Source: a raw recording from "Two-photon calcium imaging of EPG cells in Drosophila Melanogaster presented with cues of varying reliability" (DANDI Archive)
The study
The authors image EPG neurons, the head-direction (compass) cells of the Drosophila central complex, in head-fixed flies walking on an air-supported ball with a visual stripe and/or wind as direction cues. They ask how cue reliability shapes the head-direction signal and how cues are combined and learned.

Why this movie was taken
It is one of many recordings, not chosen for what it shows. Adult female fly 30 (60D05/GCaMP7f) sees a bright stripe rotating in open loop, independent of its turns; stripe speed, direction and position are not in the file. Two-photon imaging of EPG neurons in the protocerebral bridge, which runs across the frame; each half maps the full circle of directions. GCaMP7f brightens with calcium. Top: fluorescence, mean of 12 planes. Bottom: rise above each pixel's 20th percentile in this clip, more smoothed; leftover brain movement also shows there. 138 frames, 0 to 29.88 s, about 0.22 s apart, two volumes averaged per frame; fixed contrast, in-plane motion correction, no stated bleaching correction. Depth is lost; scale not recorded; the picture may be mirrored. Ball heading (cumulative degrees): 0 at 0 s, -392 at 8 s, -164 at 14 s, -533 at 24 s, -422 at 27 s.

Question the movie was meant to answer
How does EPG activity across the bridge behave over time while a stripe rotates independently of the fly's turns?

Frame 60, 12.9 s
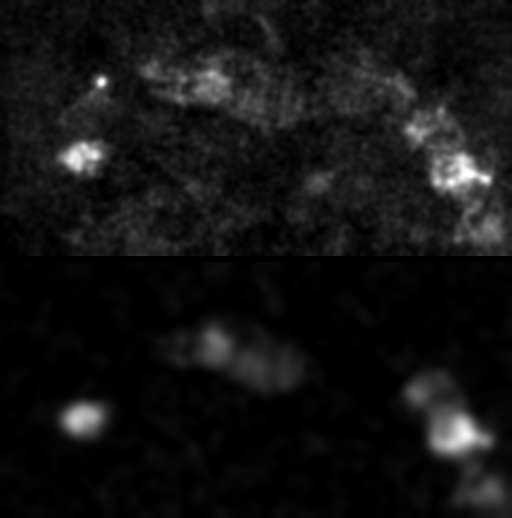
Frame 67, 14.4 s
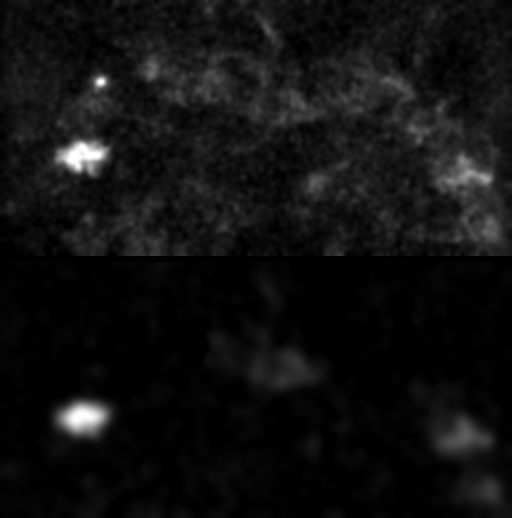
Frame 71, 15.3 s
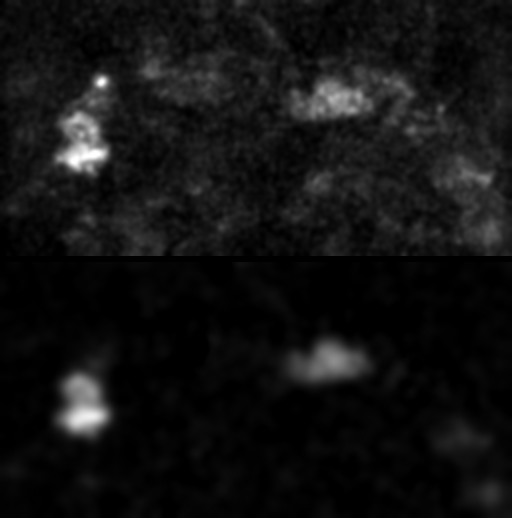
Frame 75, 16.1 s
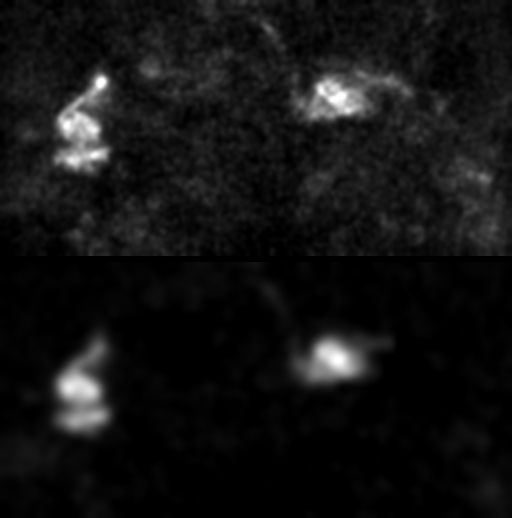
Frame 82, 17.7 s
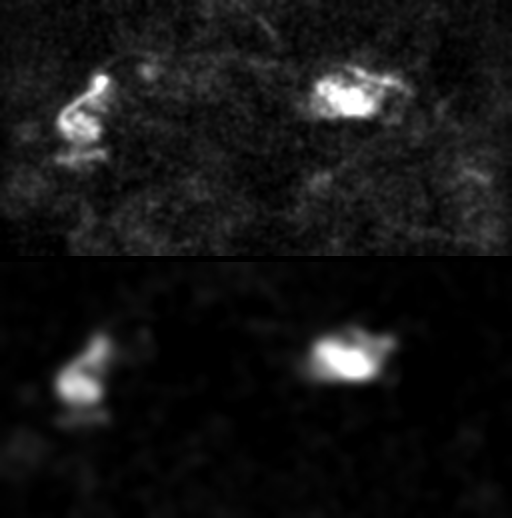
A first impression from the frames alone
The compass bump broadens and slips backward at the same map position on both circuits, about 17 s apart. Seen: at about 12.0-12.9 s, and again at 29.2-29.9 s, trailing glomeruli regain calcium in both halves while leading ones stay active. Both episodes occur when the bump sits at the second half's outer end. Known: one ring bump is copied into both halves, so a paired backward shift is a network event rather than a local one. Inference: visual drive may vanish or become ambiguous there (stripe behind the fly, display gap, arena reflection), leaving the network to relax toward an older or preferred position. Uneven ring connectivity or an uneven learned stripe-to-ring mapping could do the same. Ball reversals came 4-5 s earlier, so they fit poorly.

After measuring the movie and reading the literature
Fly compass widens, then slips backward
In one fly watching a circling bright stripe, the activity bump that serves as its internal compass widened and stalled once and widened and slipped back once, at nearly the same point on two successive laps; why it did so is untested, because the stripe's position is not in the file.

First, what could not be tested. The stripe's position is not in the file, heading is sampled once a second and ends at 27 s, and no second slow-stripe movie of this fly is listed. The cause is therefore untested. The one causal test that could be run in this movie, whether ball turning predicts bump speed, came out negative (per-second r 0.08).

What is seen is narrower than the first reader wrote. The EPG bump travels along both halves of the bridge with a lap near 17 s. In 2 of 2 named episodes, at about 12-13 s and from 29.2 s, glomeruli that the bump had left regain calcium in both halves while leading ones remain bright, far above noise. One of the two is a clear retreat, about 40 degrees; the other is mostly a stall with broadening. Locking to one place is approximate: two-half backward steps occur at four times, and only one pair is a lap apart. Stalls followed by catch-up occur elsewhere too, and the bump is also wide at 120-150 degrees.

Could the data handling have made it? Averaging two volumes smears 0.2 s, far less than episode 1 lasts. Averaging 12 planes hides depth, but a fixed spot keeps its position and brightness and both halves change together. The clip is the whole recording, so episode 2 is cut by its end. I measured the top panel, so the clip-based baseline of the lower panel is not the source. GCaMP7f decay could keep leading glomeruli lit after the bump has left, so part of the broadening may be indicator lag; it cannot explain the trailing rises. A background step at 28.8 s remains unexplained.

My preferred account, at about 40%, is that vision weakens for part of each lap and self-motion or internal dynamics show through. Positive turning has the sign to push the bump back, judged from closed loop, but the bump advanced during faster turning at 8-11 s, and one small backward step came during opposite turning. A learned mapping with a weak azimuth fits almost as well. A ring defect is less likely, since the bump was narrow at a similar place just before each episode, though the closed-loop check is weak because wind was present.

None of 4 other movies repeats it clearly, and only one was a fair open-loop comparison. The nearest opened paper, PMC9729112, used a similar slow bar and excluded rear positions as unseen. What is left as new is a single-fly example; the archived stripe trace would decide its cause.

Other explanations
Self-motion bouts without a visual gap (about 20%): the sign fits episode 1 and the turning before episode 2; overall correlation is absent, and heading after 27 s is missing.

Uneven learned stripe-to-ring mapping (about 18%): would recur per lap; inseparable from a blind zone without the stripe trace.

Ring position itself, by uneven wiring or a preferred place (about 10%): against it, the bump was narrow (0.85-0.87) at a similar phase just before each episode (5 frames each), and in closed loop bump and heading stayed related at 250-345 deg (slope -0.85, r -0.88, n=29). That closed-loop test is weak: wind was present, samples were selected by bump phase and are not independent, and vector length also fell to 0.65 at 270-300 deg.

Stripe itself paused, jumped or reversed (about 7%): not excluded.

Imaging, averaging or decoding (about 5%): see the full report.

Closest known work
Nearest opened: PMC9729112 (passages). Same: EPG imaging, bar rotating in open loop at about 18 deg/s, cue treated as unseen at 150-210 deg. Differs: no fall-back described in the passages read; missing panel behind the fly. Left as new: one individual example, in one fly, of two-half trailing re-activation near the same map position on two laps.

PMC12321575 (source, opened, passages): wider bump with weaker cue; self-motion versus vision; condition averages rather than moments within a lap.

PMC5440168 (opened, passages): angular velocity integration by P-EN neurons; closed loop; stripe skips the rear arena gap.

PMC10060160 (search result only): drift and reorientation of head-direction cells. PMC4704792 (tried, not in the open collection).

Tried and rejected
Sampling the fast same-fly movie every 9 frames made its bump look still; it laps in about 1.9 s (aliasing). The first decoder exaggerated episode 1 (a check versus 27). Turning does not predict bump speed in the main movie. Pixel participation rose only to 64 against a median of 54 in episode 1. My earlier wording that the closed-loop movie was without anomaly, and that catch-up supports recapture, was too strong and is withdrawn.

